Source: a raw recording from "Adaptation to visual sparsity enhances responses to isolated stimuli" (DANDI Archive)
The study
The authors image genetically targeted neurons of the motion-vision pathways in the optic lobe of living, head-fixed female Drosophila (2-7 days old) shown light and dark patterns. They ask whether and how these neurons adapt to stimulus sparsity, that is, whether contrast changes are rare and isolated or dense. The optic lobe has repeating columns, neighbouring columns serving neighbouring points of the visual field, and ON (brightening) and OFF (darkening) pathways.

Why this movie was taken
It is one of many recordings made for that comparison and was not chosen for what it shows. Mi1 neurons (ON-pathway medulla cells) express GRAB-ACh3.0, brighter with more extracellular acetylcholine at the cells (genotype w-/+; GACh3.0/+; R19F01/+). Top: fluorescence. Bottom: change from each pixel's clip median (grey none, white brighter, black dimmer). One plane; first minute of 15; 156 frames, each averaging 5 raw frames, about 0.38 s apart at the stated 13 frames/s (the file also gives 3). Background subtracted, smoothed (bottom more), fixed contrast; bleaching uncorrected. Speckle is photon noise; paired black and white edges may be motion; faint stripes may be stray stimulus light. Stimulus identity and timing, scale and orientation are not recorded.

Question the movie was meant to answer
Does the acetylcholine signal at Mi1 cells change during visual stimulation, and if so where, when and in which direction?

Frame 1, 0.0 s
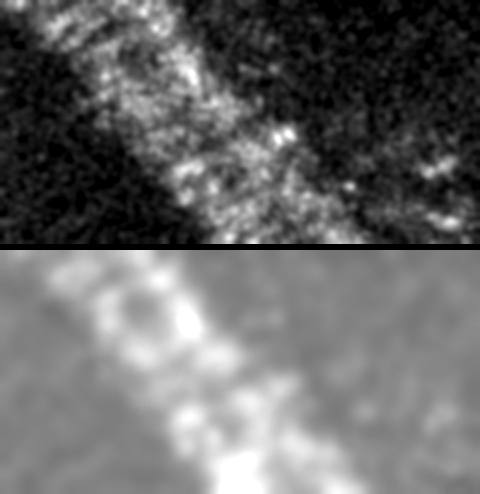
Mi1 neurons are columnar cells of the medulla, roughly one per point in visual space. From other work, their arbors receive photoreceptor-derived signals through lamina neurons such as L1, depolarize when light increases, and release acetylcholine onto T4 motion detectors and other medulla targets. The GRAB sensor sits on Mi1 membranes but reads transmitter from any nearby source, so it may report Mi1's own output, cholinergic input or spillover from neighbours. The experiment asks whether this signal follows contrast changes, and how their density alters it.

Here the labelled arbors form an oblique band, probably a medulla layer cut across several columns, with fainter neurites and a few bright spots off to one side. Its patchiness may reflect repeating column arbors, though single cells cannot be separated.

The recording opens with sensor fluorescence above its clip median along almost the whole band, strongest in several patches, weak in at least one rounded gap, and close to baseline in the surrounding tissue. Without matching dark edges, movement is an unlikely main cause. Acetylcholine may be elevated across many columns, perhaps by a visual or laser-onset response, but uncorrected bleaching would also make the first frame bright; the following frames should help separate these.

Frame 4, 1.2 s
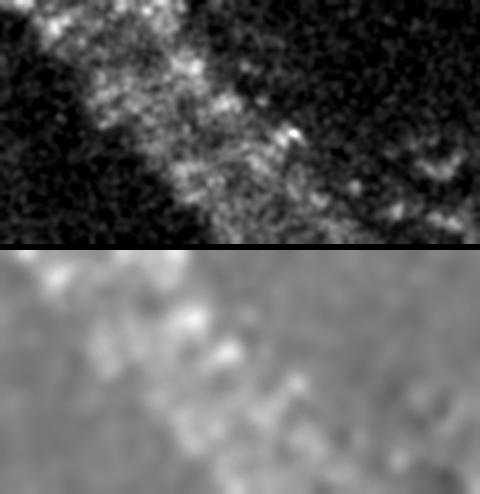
The acetylcholine signal at the Mi1 band climbs slightly along one edge, then falls away over about a second. By 0.4 s the edge facing the scattered neurites has brightened into a row of bead-like patches, perhaps column-sized arbors, while the opposite edge rises only a little. By 0.8 s the whole band has dropped by about a third, and by 1.2 s it is at less than half its peak, with two patches on the favoured edge holding on longest.

Bleaching alone would not explain the rise on one edge, though it may add to the fall. Release that starts with the recording, for instance a visual response to the scanning laser or to the display switching on, followed by breakdown by acetylcholinesterase and unbinding from the sensor, could act this fast. Recordings from other flies in this set also begin high and fall within a few seconds, so an event tied to the start is likelier than a chance burst. The edge may be a sublayer with denser cholinergic synapses or more sensor. The neurites and the bright spot beside the band shift slightly at 1.2 s, so movement probably shapes individual patches.

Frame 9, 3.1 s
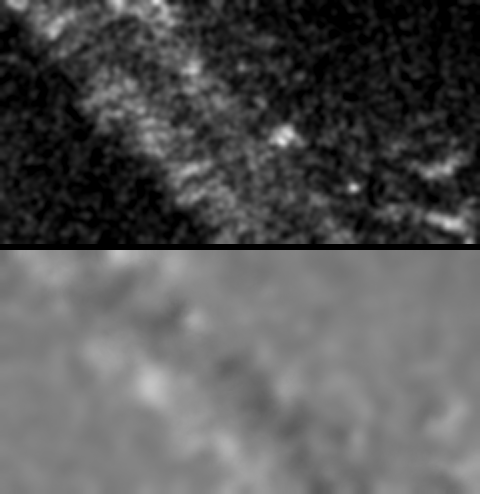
The acetylcholine signal at the Mi1 arbors settles back toward its one-minute median, and its balance across the band changes. The patches facing the neurites fade between 1.2 and 1.9 s, and by 2.3 s most of the band is near baseline. By 3.1 s, the interior and much of the formerly favoured side have slipped below median, while a strip along the opposite edge remains modestly above it.

Clearance outpacing release would explain the fall. Slow bleaching alone would not take one side below its whole-minute median this early. The reversal also shows that fixed differences in sensor density are not enough to explain the earlier edge preference. Sublayers within the band may receive acetylcholine at different times, perhaps from different cholinergic partners.

The neurites regain steady, elongated outlines from about 1.9 s, so the tissue probably settled after shifting. The landmarks still sit slightly displaced toward the neurites at 3.1 s, which would brighten rather than darken the neurite-facing edge, so a sideways shift explains the strips poorly; a small focus change remains possible.

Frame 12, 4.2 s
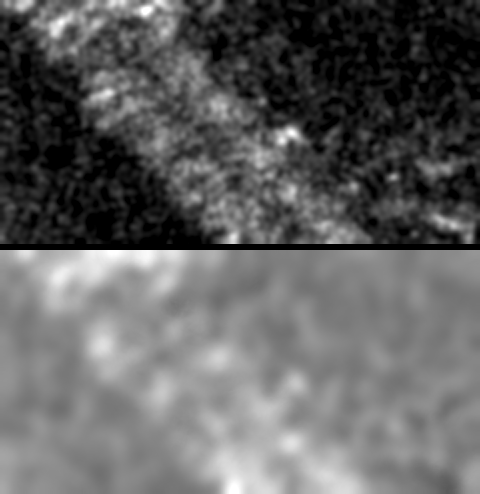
Acetylcholine around the Mi1 arbors rises again, abruptly and across many columns. From 3.1 to 3.8 s the earlier split persists, with the edge away from the neurites slightly above median and a strip on the neurite-facing side below it. By 4.2 s, within one frame interval, that low strip has filled in and patches brighten on both sides of the band, most strongly toward its two ends.

Release outrunning clearance across several columns would explain such a fast, broad rise; Mi1 itself or neighbouring cholinergic cells could be the source. Bleaching cannot produce it. The bright spot beside the band barely moves and the distal neurites do not brighten with it, arguing against a large sideways shift or a uniform gain change.

Background speckle jumps in the same frame for the first time. Speckle is photon noise, so stray light from the display has probably just come on, and a rise in acetylcholine with it is what an ON pathway would give. The mean signal in unlabelled tissue changes by less than a tenth as much as the band's, so stray light itself cannot account for the rise.

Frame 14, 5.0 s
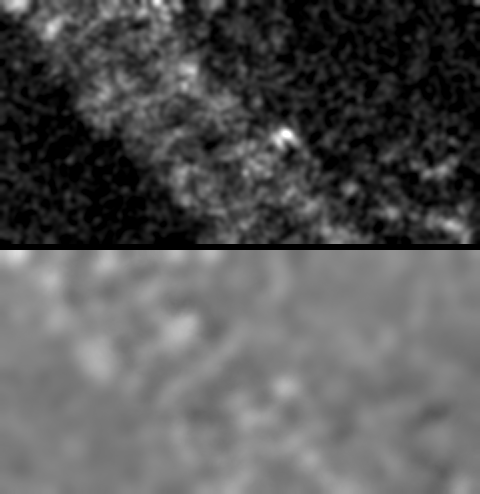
Acetylcholine at the Mi1 arbors falls back toward its median almost as quickly as it rose. By 4.6 s both ends and the far-side patches have weakened, while parts of the neurite-facing edge hold on. By 5.0 s most of the band is near baseline, with only a few isolated patches above it.

This is a transient of about a second, in which clearance again overtakes release. The sensor's own unbinding adds to the apparent decay, so the real transmitter pulse may be shorter. The uneven loss could mean columns differ in how long release continues.

Background speckle stays raised at 4.6 s and subsides from 5.0 s as the signal falls, so the transient probably follows a pulse of display light: release begins as the light comes on and is already waning before it is gone. In other work, Mi1 calcium likewise peaks at light onset and then declines to a plateau (PMC13211874).

The surviving patches do not keep exactly the same positions, and the neurites change outline with a dark patch beside them at 5.0 s, so slight movement probably shapes the local pattern. Movement less easily explains the band-wide fall.

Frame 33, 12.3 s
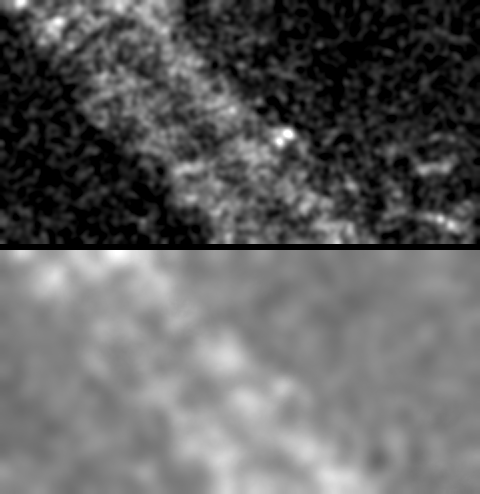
Acetylcholine at the Mi1 arbors now pulses rhythmically across the columns. After the transient at 4.2 s, the band rises at about 6.2, 8.1, 10.4 and 12.3 s, and falls to or near its median between. The pulses come about every 2 s, are similar in size at roughly a third to a half of the band's typical fluorescence, and each lasts under a second. Bleaching cannot produce such returns.

Background speckle, the photon noise expected from stray display light, rises and falls in step with every pulse. Unlabelled tissue changes its mean hardly at all and the neurites show no pulse, so the band's rise is mostly sensor signal. The simplest reading is a flickering display that drives acetylcholine release at each brightening, as expected in an ON pathway; spontaneous activity would not keep this beat with the light.

Within a pulse the columns are not identical. At 8.5 and 10.8 s the half nearer the neurites stays high or still climbs while the far half is already falling. In the dark interval at 9.6 s a small far-half group brightens before the light returns, perhaps through locally different inputs.

The tissue shifts toward the neurites between 5.4 and 7.7 s, so light and dark patches then are unreliable. At 12.3 s the landmarks are sharp and in place, making that pulse especially convincing.

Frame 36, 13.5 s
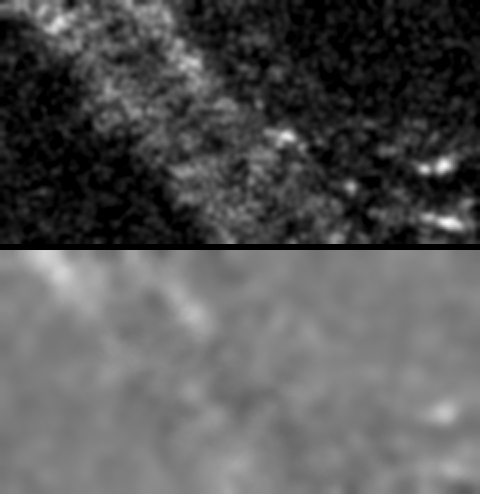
Acetylcholine around the Mi1 arbors drops back from its band-wide peak to near median within about a second, as clearance again overtakes release. The fall is uneven in the same way as at 8.5 and 10.8 s: by 12.7 s the far half has lost most of its signal while the half nearer the neurites is still well raised. By 13.1 s that has largely faded too, and by 13.5 s the nearer half is at or slightly below median while two patches at the far end are raised, perhaps different columns. Columns in the two halves therefore seem to differ consistently in how long release lasts.

The neurites do the opposite, brightening above median at 13.1 and 13.5 s. A small focus shift probably brings them into the plane, and may deepen the band's late fall. The initial fall precedes this, so it is better evidence of clearance.

Background speckle quietens after 12.7 s, as it did at the end of each earlier pulse. Darkening of the display would explain both, as expected for an ON pathway, although the stimulus itself is not recorded.

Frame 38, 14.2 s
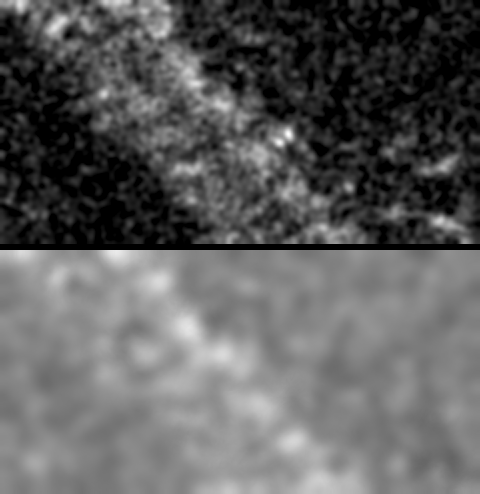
Acetylcholine at the Mi1 arbors rises again on the two-second beat, starting locally and then spreading across the columns. At 13.8 s, before the light returns, a patch on the neurite-facing edge strengthens in the far half and a weaker one appears in the interior, while parts of the nearer half stay slightly below median. By 14.2 s a beaded row has brightened along most of that edge, with a milder rise across the interior and both halves about equally raised, so release outpaces clearance again.

The row resembles the one at 0.4 s, which partly revives the idea of a sublayer with denser cholinergic synapses or more sensor.

The neurites fade toward median as the band rises, so refocusing may account for some of the nearer half's recovery. The bright spot beside the band stays in place, making a large sideways shift unlikely.

Background speckle jumps with the rise to its highest level so far, again pairing brightening with release. Unlabelled tissue also rises by about a quarter as much as the band, so stray light may inflate this particular peak, but it cannot make all of it.

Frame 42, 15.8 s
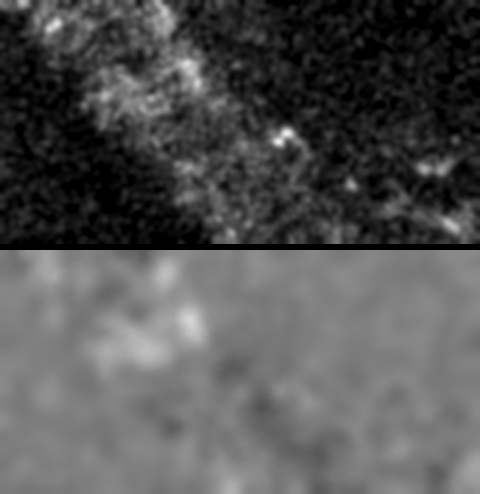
Acetylcholine around the Mi1 arbors fades from the pulse in the same order as before, and then one small column group brightens in the dark interval. By 14.6 s the beaded row has faded in the half far from the neurites while the nearer half is still climbing through its interior and edges; it then falls toward median by 15.0 and 15.4 s. By 15.8 s a compact cluster in the far half has strengthened across much of the band's thickness, while parts of the nearer half lie below median.

The far-first fall now recurs in several pulses, so it probably reflects a lasting difference between the columns or in the light reaching them rather than activity wandering along the band. The cluster also has precedents, at 9.6 and 13.8 s, and at those times too the background speckle was quiet. It is therefore not stray light. A brightening of one group while the light is down could be local spontaneous release, a darkening-driven cholinergic input, or escape from inhibition; its spread through the layer fits one or a few neighbouring columns better than a sublayer.

The bright spot streaks at 15.0 s, so movement may blur part of the fall, but by 15.8 s it is sharp and in place, making the local rise more convincing.

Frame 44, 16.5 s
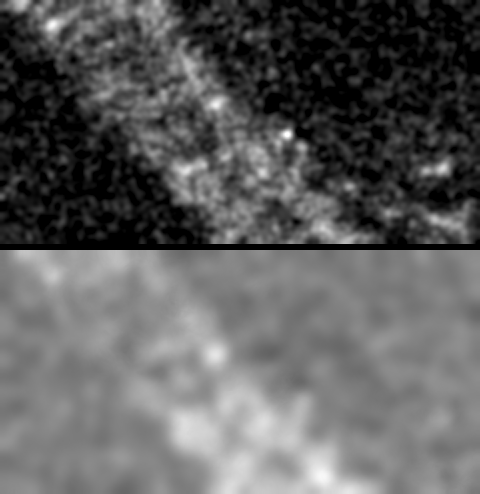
Acetylcholine at the Mi1 arbors rises in the next two-second pulse, most strongly in the columns nearer the neurites. By 16.2 s the far-half cluster has weakened somewhat and lost its compact outline, while the nearer half, partly below median at 15.8 s, rises first toward its end. By 16.5 s that half is strongly raised through much of the band's thickness, and a compact patch brightens on the neurite-facing edge near mid-band.

The far half does not clear as this happens: it stays raised and gains slightly. So this is not an exchange between two groups but a broad pulse that is much larger in the nearer half, added to a far-half group that was already active. The nearer half's preference for long, large responses matches earlier pulses and suggests that columns differ in their light drive or release.

Background speckle returns with the rise, as in every earlier pulse, supporting a response to brightening. Unlabelled tissue barely changes its mean, so stray light cannot explain it. The bright spot stays in place but shrinks, and the neurites change outline, so a slight focus shift may reshape individual patches.

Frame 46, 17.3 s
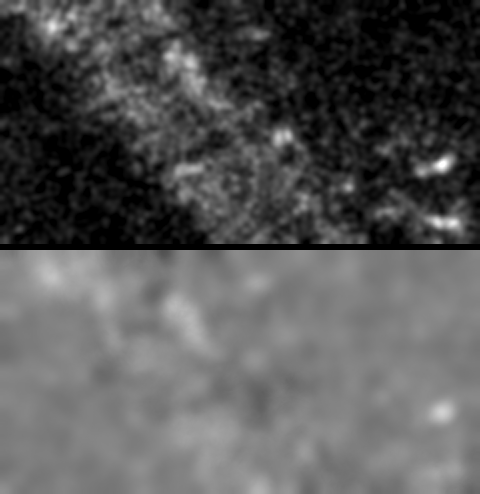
Acetylcholine at the Mi1 arbors falls from its nearer-half peak to near median within about 0.8 s, and one edge clears last. By 16.9 s the nearer half has weakened, while the compact patch on the neurite-facing edge has lengthened into a bright strip reaching into the far half. By 17.3 s the nearer half is close to median and only a weaker piece of that strip, farther along the band, and a patch at the far end stay raised. Release probably stops in most columns while a few continue or clear more slowly.

A focus shift complicates 16.9 s: the bright spot beside the band nearly vanishes as the neurites flare. By 17.3 s the spot is back, though the neurites remain bright, so the band's low signal is probably partly real clearance.

Background speckle persists at 16.9 s and quietens at 17.3 s. This repeated pairing fits a light-linked ON signal, but stray light could inflate the peaks.

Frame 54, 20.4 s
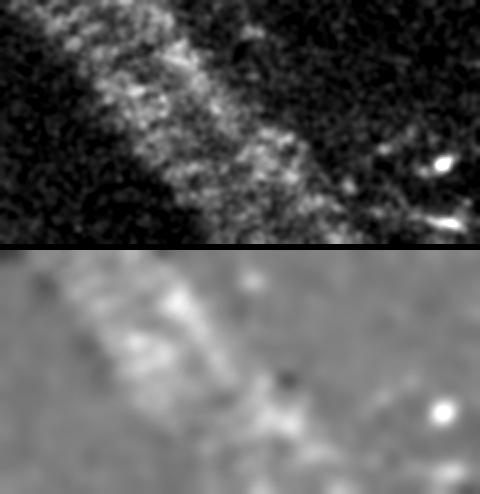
The two-second pulses stop, and acetylcholine instead stays raised around one group of Mi1 columns in the far half. No band-wide pulse arrives near 18.2 s, where the next was due, and background speckle stays quiet, so the flickering light has probably ended. The strip on the neurite-facing edge joins a patch across the band's thickness by 18.1 to 18.5 s, and this group stays high through 19.6 s while most other columns remain near median.

This is the same site that brightened in dark intervals between pulses, as at 9.6 and 15.8 s. A group that rises when the light is down and stays up when flicker ends could receive a darkening-driven or steady local visual input, or release spontaneously. Its persistence suggests continued or repeated release, since the pulses cleared within about a second. The bright spot beside the band keeps its place through 19.2 s, making this local rise convincing.

The later spread is less secure. By 20.0 s the far group brightens further and a strip extends into the nearer half; by 20.4 s both edges are raised. However, the bright spot gives way to a dark patch, the neurites flare, and dark patches line the opposite margin, so a focus shift or displacement probably adds to any real release.

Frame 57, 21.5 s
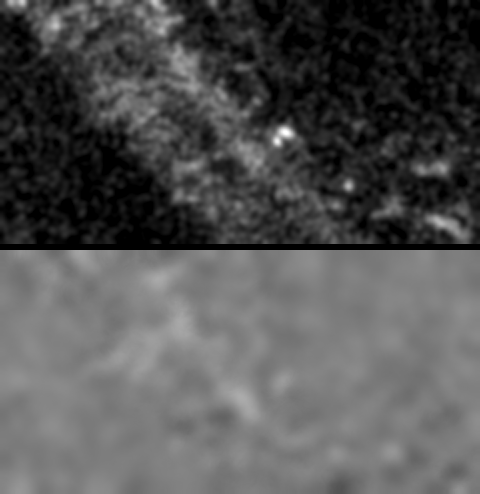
Acetylcholine stays high around the same far-half group of Mi1 columns, then clears. By 20.8 s the bright spot beside the band is back and the neurites have lost their flare, so much of the band-wide peak at 20.4 s was probably displacement or refocusing. The far-half cluster nevertheless remains raised through most of the band's thickness at 20.8 and 21.2 s, with a weaker strip toward the nearer end. Its survival after the landmarks return supports a real local signal.

This group has now been raised for about three seconds, much longer than the one-second pulses took to clear, so release there was probably sustained or repeated. By 21.5 s the cluster has faded to a faint trace, as expected if clearance finally overtakes release. The small strip left on the neurite-facing edge lies beside dark patches and may partly be movement.

Background speckle stays at its quiet level throughout, so neither the rise nor the fall of this group accompanies a flash like the earlier ones; a steady or local image, or spontaneous release, is more likely.

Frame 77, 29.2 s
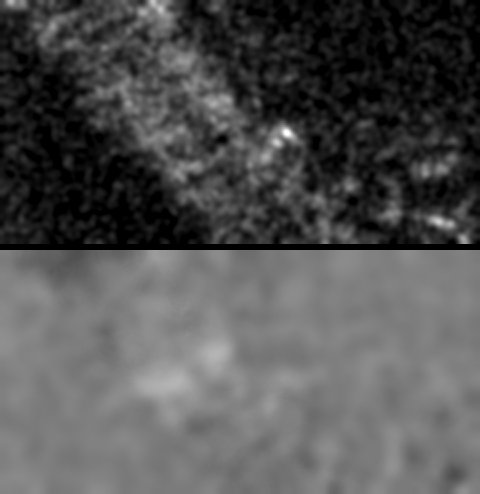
Acetylcholine at the Mi1 arbors fluctuates weakly for several seconds, and then a stronger rise appears at the far end of the band and spreads along it. The far-half group brightens again at 22.3 s, and smaller changes follow, several of them together with neurite flares. By 26.5 s much of the band is below median although the bright spot and neurites hold their places, so a lull in release is plausible and the median probably includes ongoing release.

At 26.9 s the far end brightens, and by 27.3 s the whole far half is raised by as much as in an earlier pulse, while the middle and nearer half stay low. By 27.7 s the signal has reached mid-band as the far end fades, and by 28.1 s it is strongest in mid-band; it is gone at 28.5 s. The neurites flare from 27.7 s, so refocusing probably adds to the later stage, but the far-half rise comes first, with the landmarks in place.

Columns map neighbouring points in the visual field, so a bright feature moving across it would recruit them in sequence, although a spontaneous wave is not excluded. Recordings from other flies also brighten around 27 to 28 s, which favours a shared visual stimulus. At 29.2 s two mid-band patches remain on opposite edges, perhaps one or a few columns, while the far end dips.

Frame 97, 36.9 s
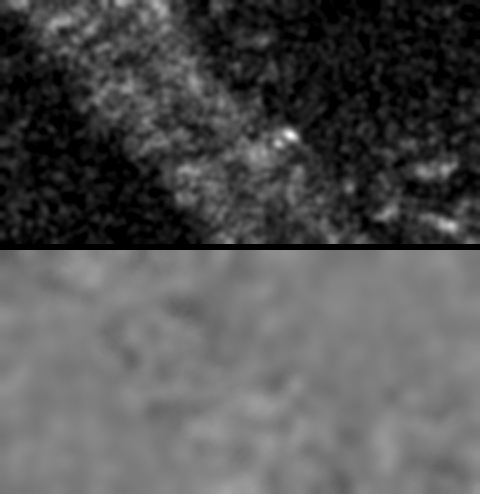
Acetylcholine at the Mi1 arbors enters a quieter phase, with neither two-second pulses nor a travelling rise. The two aligned mid-band patches fade by 30.4 s, the far half slips slightly below median by 31.9 s, and by 33.1 s low patches extend into the nearer half. The neurites are near their usual places at 33.1 s, so reduced release is plausible.

The small rises that do occur, at 30.8, 34.2 and 36.5 s, all come with a neurite flare and a dark patch in place of the bright spot, and end when these landmarks return. They are therefore probably brief focus shifts, as might follow the fly's own movements, rather than release. With landmarks restored, the band is still slightly low at 35.8 s; by 36.9 s the nearer half is at its median while parts of the far half stay just below.

A weaker or sparser stimulus, adaptation, or less spontaneous release could explain the lull. Background speckle stays quiet, so there is no sign that flashes like the earlier ones continue; the lull need not mean that the cells have lost responsiveness. Bleaching may now contribute.

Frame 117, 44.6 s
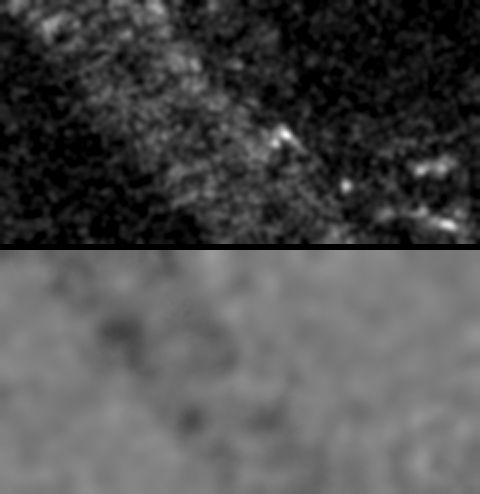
Acetylcholine at the Mi1 arbors stays in its quieter phase, interrupted by one local rise in columns at the far end. By 38.1 s the middle and nearer half have slipped below median. At 38.8 s the far end brightens strongly through the band's thickness, then fades at 39.2 s; by 39.6 s only weak patches remain there and along the far-side edge, and by 40.0 s the rise is gone. The nearer half and middle stay low throughout.

The neurites flare and the bright spot is nearly lost at 38.8 and 39.2 s, so refocusing probably adds to this rise. It does not explain it fully, because the stronger flare at 43.5 to 43.8 s leaves the far end below median. Local release followed by clearance is therefore plausible, and other flies in this set also brighten at about 38 to 40 s, which suggests a shared visual stimulus reaching these columns.

After 44.2 s the bright spot and neurites return toward their places while low patches remain in both halves, strongest on the far-side edge. Weaker visual drive, adaptation or less spontaneous release could sustain this lull; bleaching probably adds to it, but cannot explain the far-end rise.

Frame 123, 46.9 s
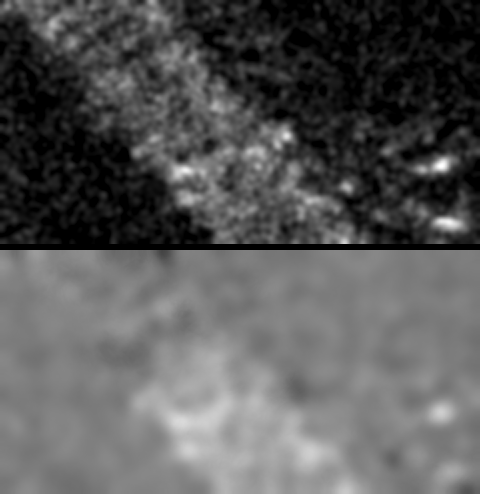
The quieter phase ends as Mi1 columns in the nearer half show a strong acetylcholine rise. The band is still slightly low at 45.4 s. By 46.2 s the far end brightens along its far-side edge while a strip on the neurite-facing edge stays low. By 46.5 s that rise is weakening and a patch appears at the nearer end. Within the next frame interval, the nearer half brightens through the band's thickness to about mid-band, as much as in an early pulse, while the far end returns near median.

Rapid release across neighbouring columns, outrunning clearance, would explain this. The sensor clearly still responds, so bleaching or lost sensitivity cannot account for the whole lull; weaker drive or reduced release remains plausible. The signal starts at one end, then at the other, and leaves much of the far half unresponsive, so it does not simply travel through adjacent columns. Separate visual features or spontaneous activity could recruit such groups; other flies in this set also brighten at about 46 to 48 s, favouring a shared stimulus.

The bright spot keeps its place through 46.9 s, and the landmarks show no sideways shift at 46.2 s. Two neurite segments brighten at 46.9 s, so slight refocusing may add to the rise.

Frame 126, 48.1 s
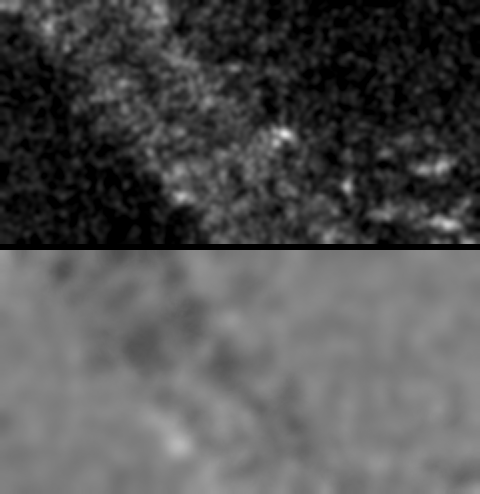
Acetylcholine around the nearer-half Mi1 columns stays high briefly, then clears, and the band returns to its quieter state. At 47.3 s the nearer half is still raised but broken into separate patches. By 47.7 s it has dropped most of the way to median, and by 48.1 s much of the middle and far half lies below median, leaving one small raised patch on the nearer half's far-side edge. A transient of about a second, like the early pulses, fits release ending and clearance taking over, with perhaps one site releasing longer.

The neurites flare at 47.3 s and a dark patch sits beside the bright spot, so refocusing probably shapes those patches. It is unlikely to make the transient: the nearer half was already at full height at 46.9 s, when the flare was slight, and the comparable flare at 43.5 to 43.8 s left that half near or below median. The steepest fall, from 47.3 to 47.7 s, also occurs while both disturbances persist. With the landmarks restored at 48.1 s, the low signal more plausibly reflects reduced release, plus some bleaching.

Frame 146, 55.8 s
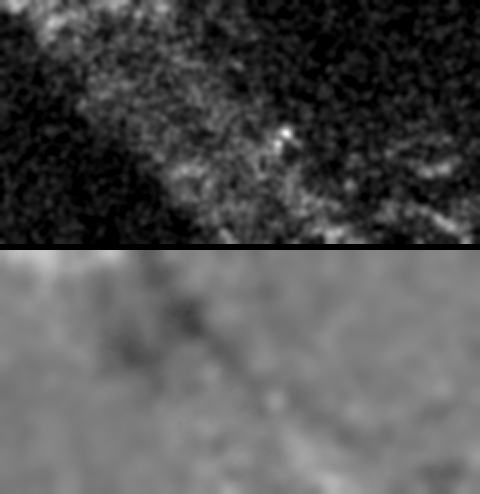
Acetylcholine at the Mi1 arbors stays low for about six seconds, reaching its lowest level of the minute near 53.5 s, and then rises locally, first in the nearer half and then at the far end. From 48.5 to 54.2 s the far half and mid-band stay mostly below median, with the last raised patch in the nearer half gone by 48.5 s. Brief neurite flares at 50.0 and 52.3 s, with the bright spot lost, lift the band slightly and are probably focus shifts; between them the landmarks are in place, so reduced release plus some bleaching is plausible.

At 54.6 and 55.0 s the neurites flare again as the nearer half brightens. By 55.4 s the flare is gone and the bright spot back, yet most of the nearer half is still modestly raised, so release in those columns is likely. By 55.8 s the far end brightens too, while much of the remaining far half is still low. Release in separate column groups could explain this, and bleaching cannot.

A dark line follows the neurite-facing edge at 55.8 s and the far-end rise lies at the imaged border, so movement may contribute. Other flies in this set also brighten at about 55 to 57 s, which favours a visual origin.

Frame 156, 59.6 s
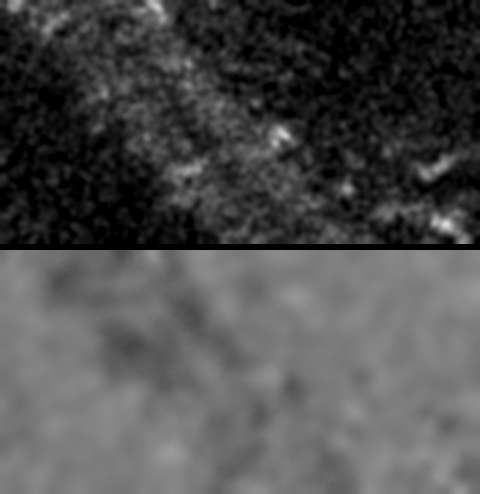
Acetylcholine at the Mi1 arbors finishes its local rise at the far end and ends the minute low, mainly in the far half. The far-end signal strengthens to a peak at 56.2 s, as the nearer half fades toward median, and at 56.5 s raised patches remain along the far-side edge while a dark line follows the neurite-facing edge. The bright spot and neurites show almost no sideways shift then, so local release is plausible, although a focus change could still shape the light and dark edges. The rise mostly disappears by 56.9 s. The patches on the neurite-facing edge at 57.7 s, and the stronger nearer-half signal at 58.1 s, accompany a neurite flare, so refocusing probably contributes.

With the flare gone at 58.5 s, low patches appear in the far half and persist, extending into the nearer half by 59.6 s. Reduced release plus accumulated bleaching could explain this.

Over the minute, the signal changes in both directions: a start-up decline, then seven pulses about 2 s apart in step with stray display light, then mostly low levels with a few local rises. The loss of large pulses follows the end of the flickering light, so a change in visual drive is a simpler explanation than adaptation, which this minute cannot test.

